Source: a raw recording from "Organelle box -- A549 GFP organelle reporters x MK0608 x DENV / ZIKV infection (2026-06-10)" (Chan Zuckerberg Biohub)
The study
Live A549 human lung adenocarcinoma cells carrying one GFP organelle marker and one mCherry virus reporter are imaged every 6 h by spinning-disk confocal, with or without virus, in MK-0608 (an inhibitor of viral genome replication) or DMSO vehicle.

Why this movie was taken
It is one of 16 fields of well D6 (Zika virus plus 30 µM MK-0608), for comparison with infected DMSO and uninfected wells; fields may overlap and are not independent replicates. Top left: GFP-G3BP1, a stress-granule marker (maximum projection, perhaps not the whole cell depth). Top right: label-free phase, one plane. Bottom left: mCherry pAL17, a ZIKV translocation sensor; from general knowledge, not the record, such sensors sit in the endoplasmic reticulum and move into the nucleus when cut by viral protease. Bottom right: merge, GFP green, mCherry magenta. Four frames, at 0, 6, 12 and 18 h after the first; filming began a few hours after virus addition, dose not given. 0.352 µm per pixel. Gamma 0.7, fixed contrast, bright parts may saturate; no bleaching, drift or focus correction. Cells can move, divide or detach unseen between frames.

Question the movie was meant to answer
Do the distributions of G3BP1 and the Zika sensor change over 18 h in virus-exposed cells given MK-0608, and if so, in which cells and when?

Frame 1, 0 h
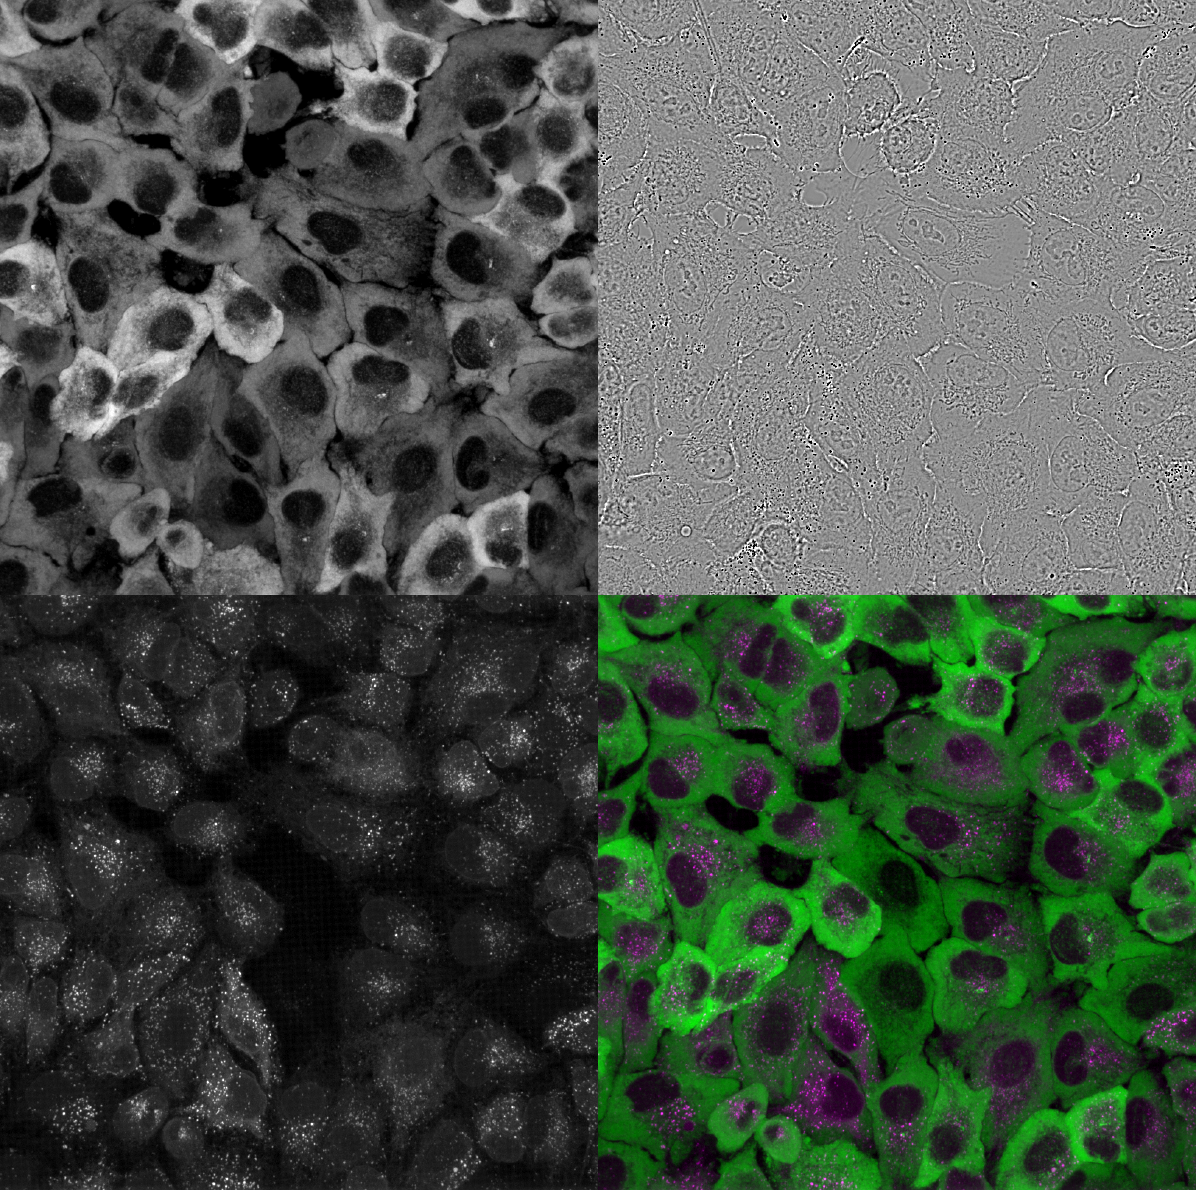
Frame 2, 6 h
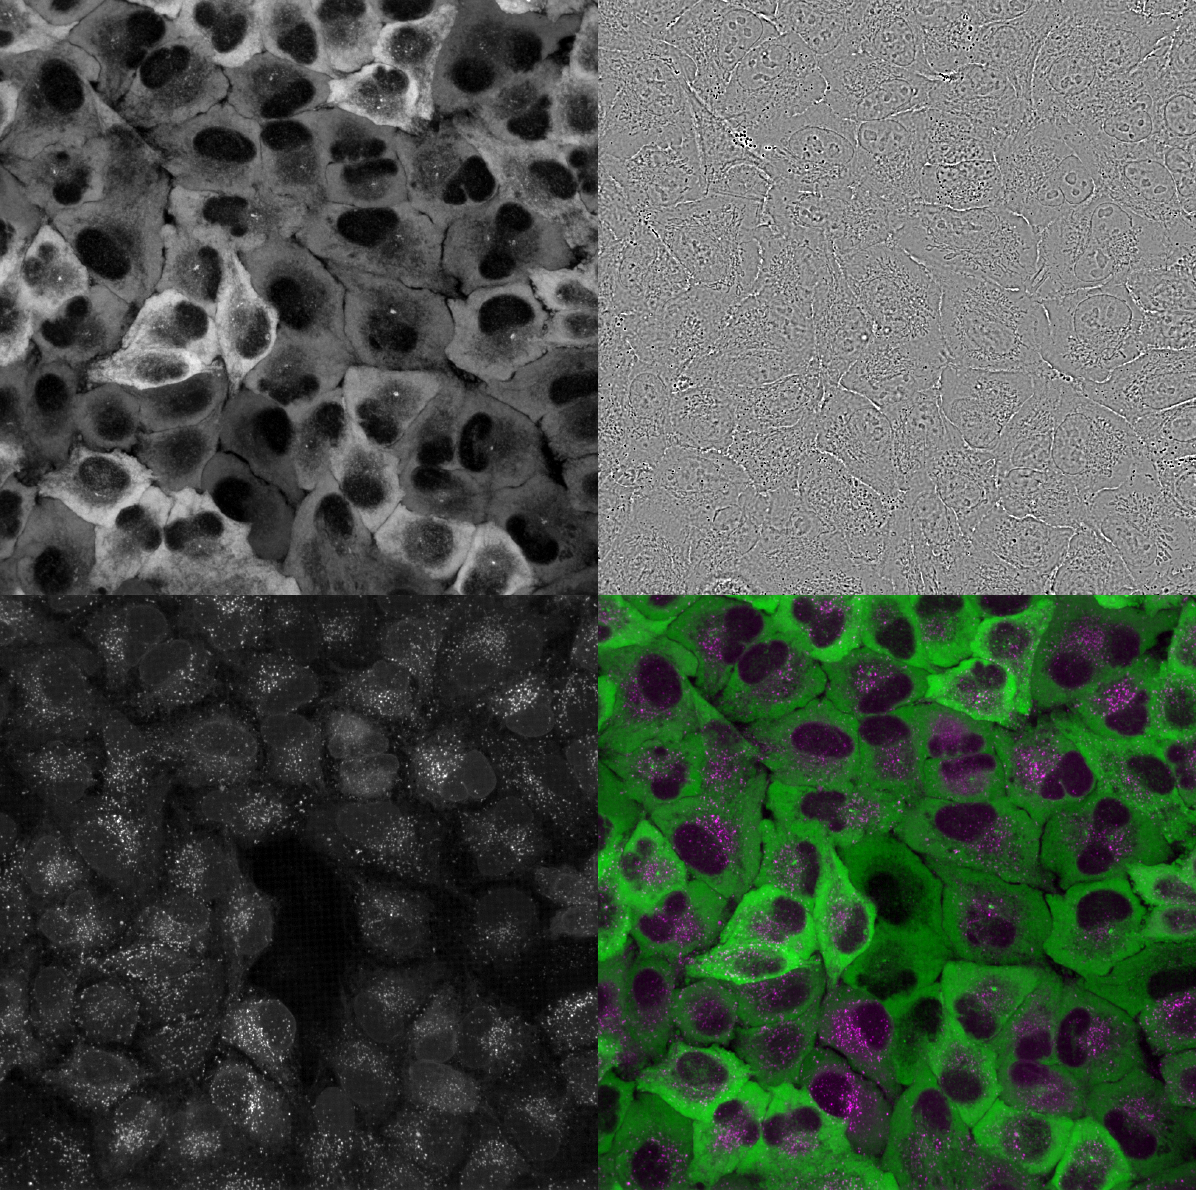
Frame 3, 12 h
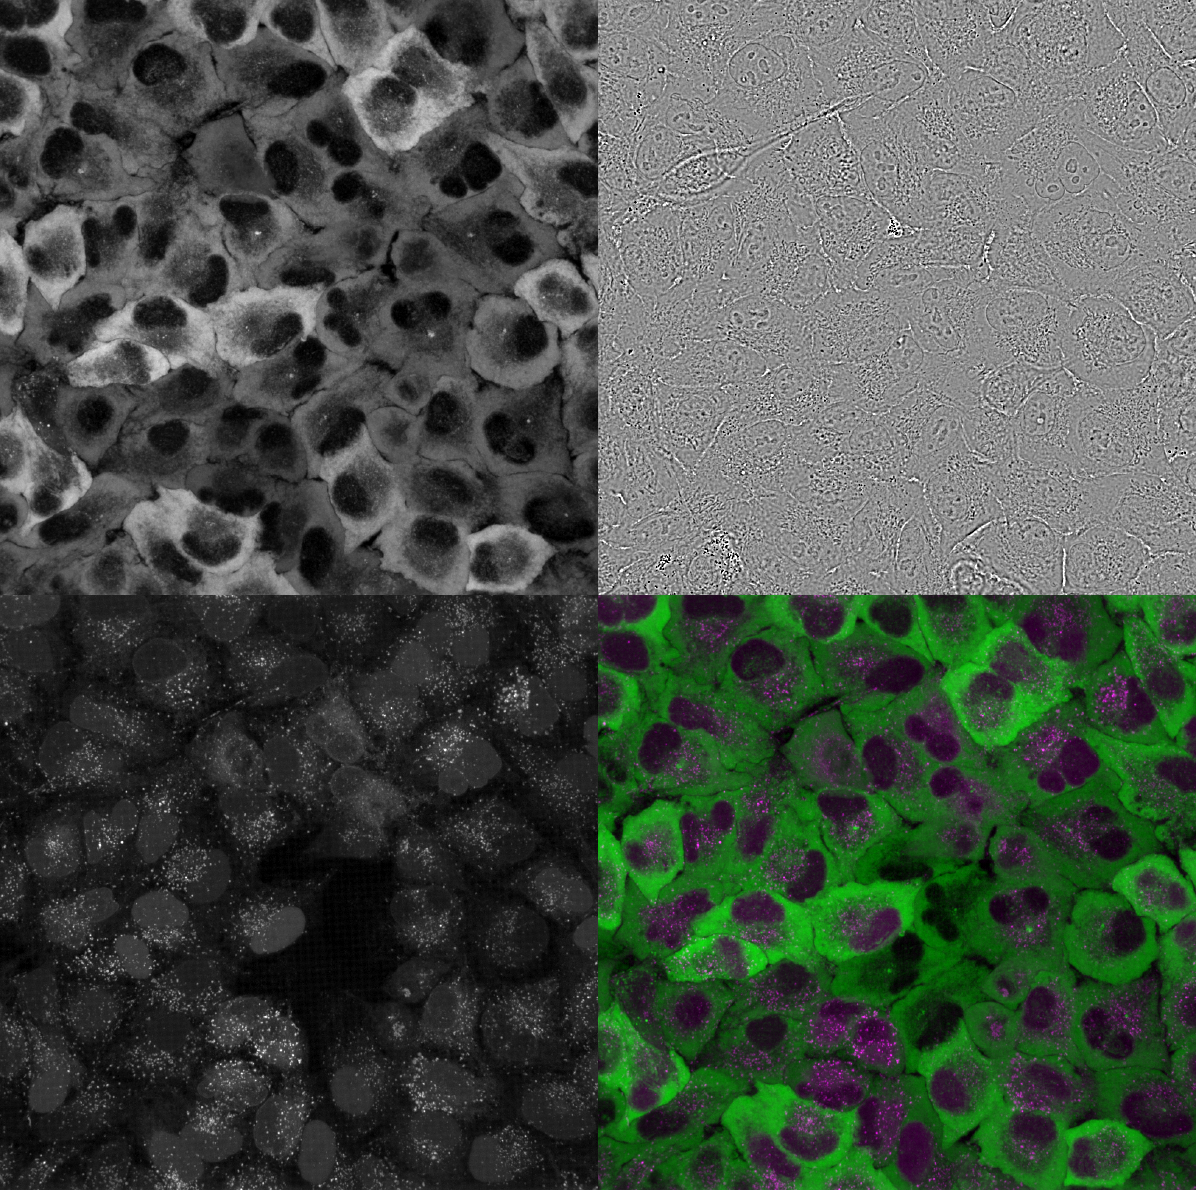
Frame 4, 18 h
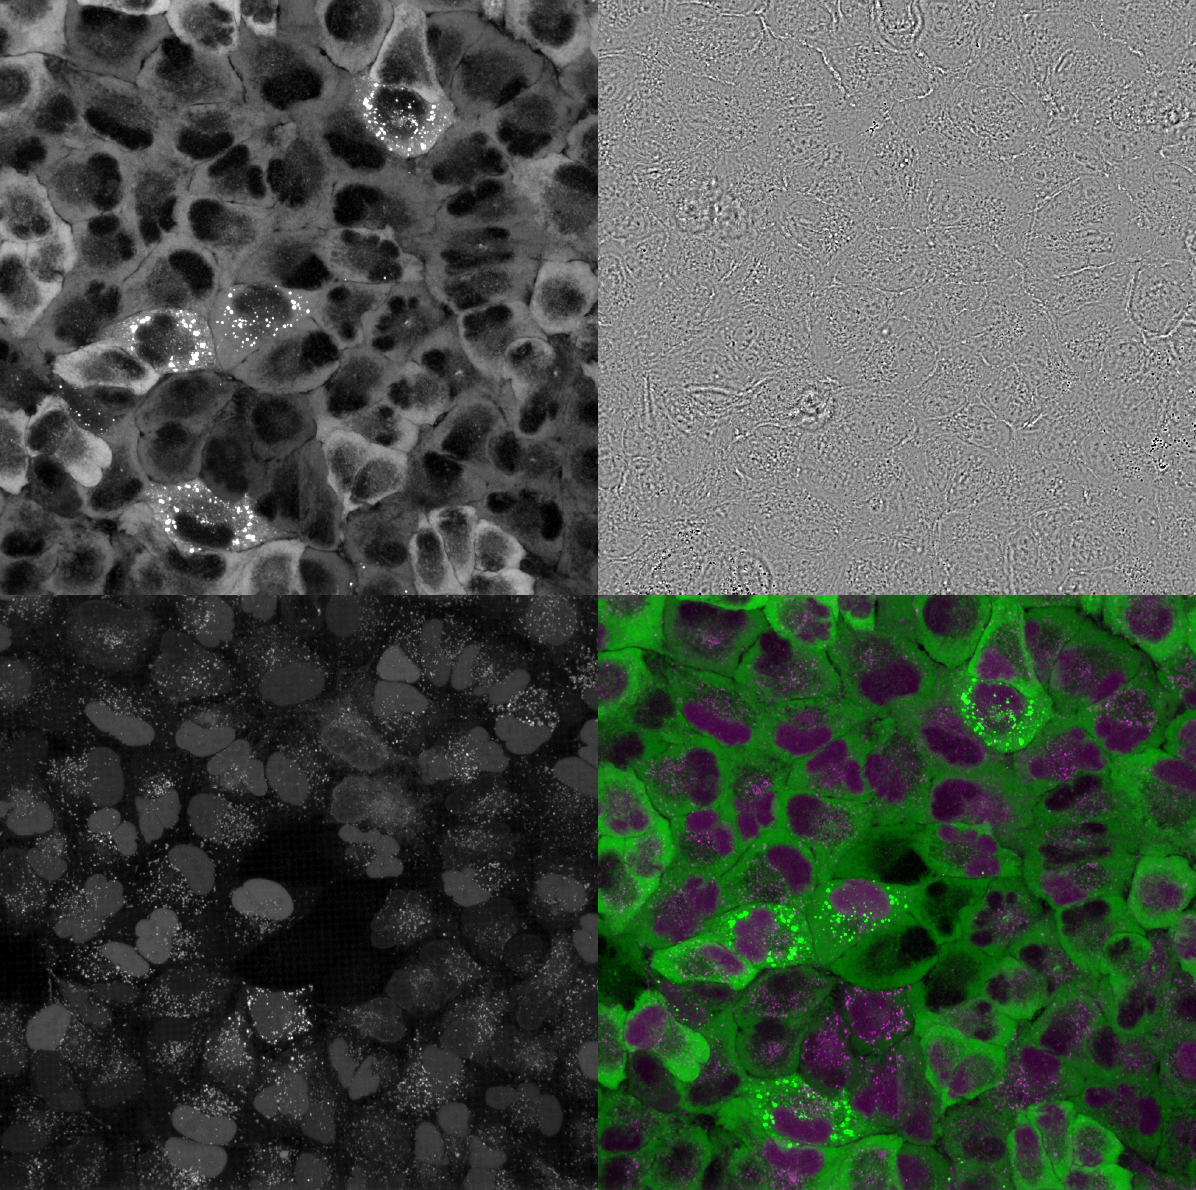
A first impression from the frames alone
Nuclear sensor appears before G3BP1 condensation. At 12 h the cells lying where the left-centre pair later condensed G3BP1 had sensor-filled nuclei and diffuse G3BP1; at 18 h both have dozens of foci. Many other sensor-filled cells still lack foci. I infer an order, protease activity first and condensation later in a subset, which would suit a late trigger such as accumulating double-stranded RNA. Identities across 6 h are probable rather than tracked.

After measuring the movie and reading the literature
Zika sensor fills two nuclei before G3BP1 clumps
In two neighbouring drug-treated, Zika-exposed lung cells a sensor of viral protease filled the nucleus at least one frame before the stress-granule protein G3BP1 clumped, and three of four fields from that well fit this order, but most sensor-filled cells had not clumped by 18 hours, a few cells clumped without it, and the cause is untested.

No cell could be tracked across 6 h and no stain tests the cause, so this is an order inferred from matched cells and counts.

An ER-anchored Zika sensor reports viral protease by moving to the nucleus; GFP-G3BP1 reports condensation when translation stops or RNA is degraded. In the named pair, 2 of 2 nuclei were sensor-filled at 12 h (96th and 97th percentile of 73) with diffuse G3BP1; at 18 h the matching cells had 11 and 25 strict-threshold foci. Projection and reduction in size could hide very small foci at 12 h, but cannot explain the 18 h foci, which mock lacks.

Other cells in the movie are less clear. The top-right granule cell was not measurably filled at 12 h, one dim cell already looked speckled at 12 h, and a neighbour more filled than either member of the pair never condensed.

Across four fields of the MK-0608 well, 64 of 295 nuclei were filled at 12 h (mock 2 of 78) with no filled granule cell by threshold. At 18 h, 22 of 148 filled nuclei had foci, and 22 of 25 granule cells were filled. Three of the four fields fit sensor first. The fourth does not: at 6 h two cells had foci and unfilled nuclei, one blebbing, when filling was at mock level. Single unfilled cells with foci also occur in D6_3 and in DMSO at 18 h. These meet the first reader's refutation criterion in kind, at a lower rate.

In DMSO both events come earlier: foci in 4 of 26 filled nuclei at 6 h and 21 of 50 at 12 h. Their order is not resolved there, and some nuclei were only partly filled when foci appeared. The comparison is one well per arm.

Part of the order is base rate, because filling is common and foci are rare. Sensor level does not predict which filled cells have foci (p=0.64). Double-stranded RNA sensing is plausible but untested: in A549, Zika raises phosphorylated eIF2alpha only after 12 h, through PKR, and 10% of infected cells have stress granules at 24 h. Wild-type A549 are reported to make RNase L bodies in response to double-stranded RNA, and G3BP1 cannot tell these apart.

The nearest paper opened is PMC10830107, in fixed cells. A dengue reporter enters nuclei from about 8 h, so the order is what the literature predicts. What remains as new is seeing both reporters in one living field. Frames every 15-30 min, with tracking, are needed to measure the lag.

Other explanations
1. BASE-RATE ORDER (35% as a sufficient account): filling is common (148 filled nuclei at 18 h) and foci rare (25 thresholded granule cells), so a granule cell would often be filled first even if the two were unrelated. Weakly against: 22 of 25 granule cells are filled, against 148 of 299 nuclei overall in the four fields. Both also rise with time, and without tracking this is not excluded.
2. RNase L-DEPENDENT BODIES rather than stress granules (about 50%): PMC10830107 states that wild-type A549 make these, not stress granules, in response to double-stranded RNA. The foci are small, round and numerous. G3BP1 alone cannot separate them. This changes the name of the foci, not the order.
3. GENERAL STRESS OR DEATH unrelated to the protease (about 10% for the pair; about 60% for the D6_9 exceptions, one of which is blebbing, and neither of which is seen as a granule cell at 12 h).
4. REPORTER EXPRESSION: the pair is GFP-bright and extra G3BP1 favours condensation. Against it as sole cause: GFP-bright mock cells and the equally bright neighbour have no foci, and GFP-dim cells do. It may contribute.
5. MISMATCHED CELLS across 6 h (about 10% for the pair).
6. DISPLAY, PROJECTION OR FOCUS ARTEFACT (below 3% for the 18 h foci; perhaps 10% that small foci at 12 h were missed).

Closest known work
NEAREST: PMC10830107 (opened in part). Same: A549, ZIKV, G3BP1; 10% of ZIKV-infected cells had stress granules at 24 h, nearly all p-eIF2alpha-positive; wild-type A549 make RNase L bodies in response to double-stranded RNA. Differs: fixed cells, no protease sensor, no order in time in the passages read.
PMC10653888 (opened in part). Same: A549 with ZIKV; p-eIF2alpha rises after 12 h and peaks at 24 h, PKR-dependent, described as surprisingly late because infectious virus is out by 12 h. Differs: population assays, no live G3BP1.
PMC9640912 (opened in part). Same kind of ER-anchored protease reporter, nuclear from about 8 h after DENV infection. Differs: U2OS, DENV, no G3BP1.
PMC6613768 (opened in part). ZIKV suppresses arsenite-induced granules in Huh7; fixed cells.
PMC13497286 (opened in part). Live G3BP1 granules with MHV and SFV, not a flavivirus.
PMC8857493 (abstract opening only). Flavivirus-driven granule disassembly.
LEFT AS NEW: both reporters followed in one ZIKV-exposed field, at 6 h steps. I did not find that in these few searches.

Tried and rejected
A low foci threshold counted normal GFP texture and called 10-25 mock cells positive; discarded. Thresholds were recalibrated until mock gave zero; the chosen pair was picked for that reason, so it also misses weak granule cells. The first recalibration script printed nothing and was rewritten. Automatic tracking was not attempted because cells move and change shape too much in 6 h. That brighter nuclear sensor predicts foci was tested at 18 h and not supported (p=0.64). Flagged 'foci, not filled' cells: D6_9 at 6 h gave 6 by threshold, but the images show two strong granule cells, the rest being mostly neighbours; C6_11 at 18 h gave 3, two dimly filled and one unfilled; D6_12 gave 2 at 18 h, one an empty segment with sensor 0, the other (170,144), ratio 1.25, not checked closely.

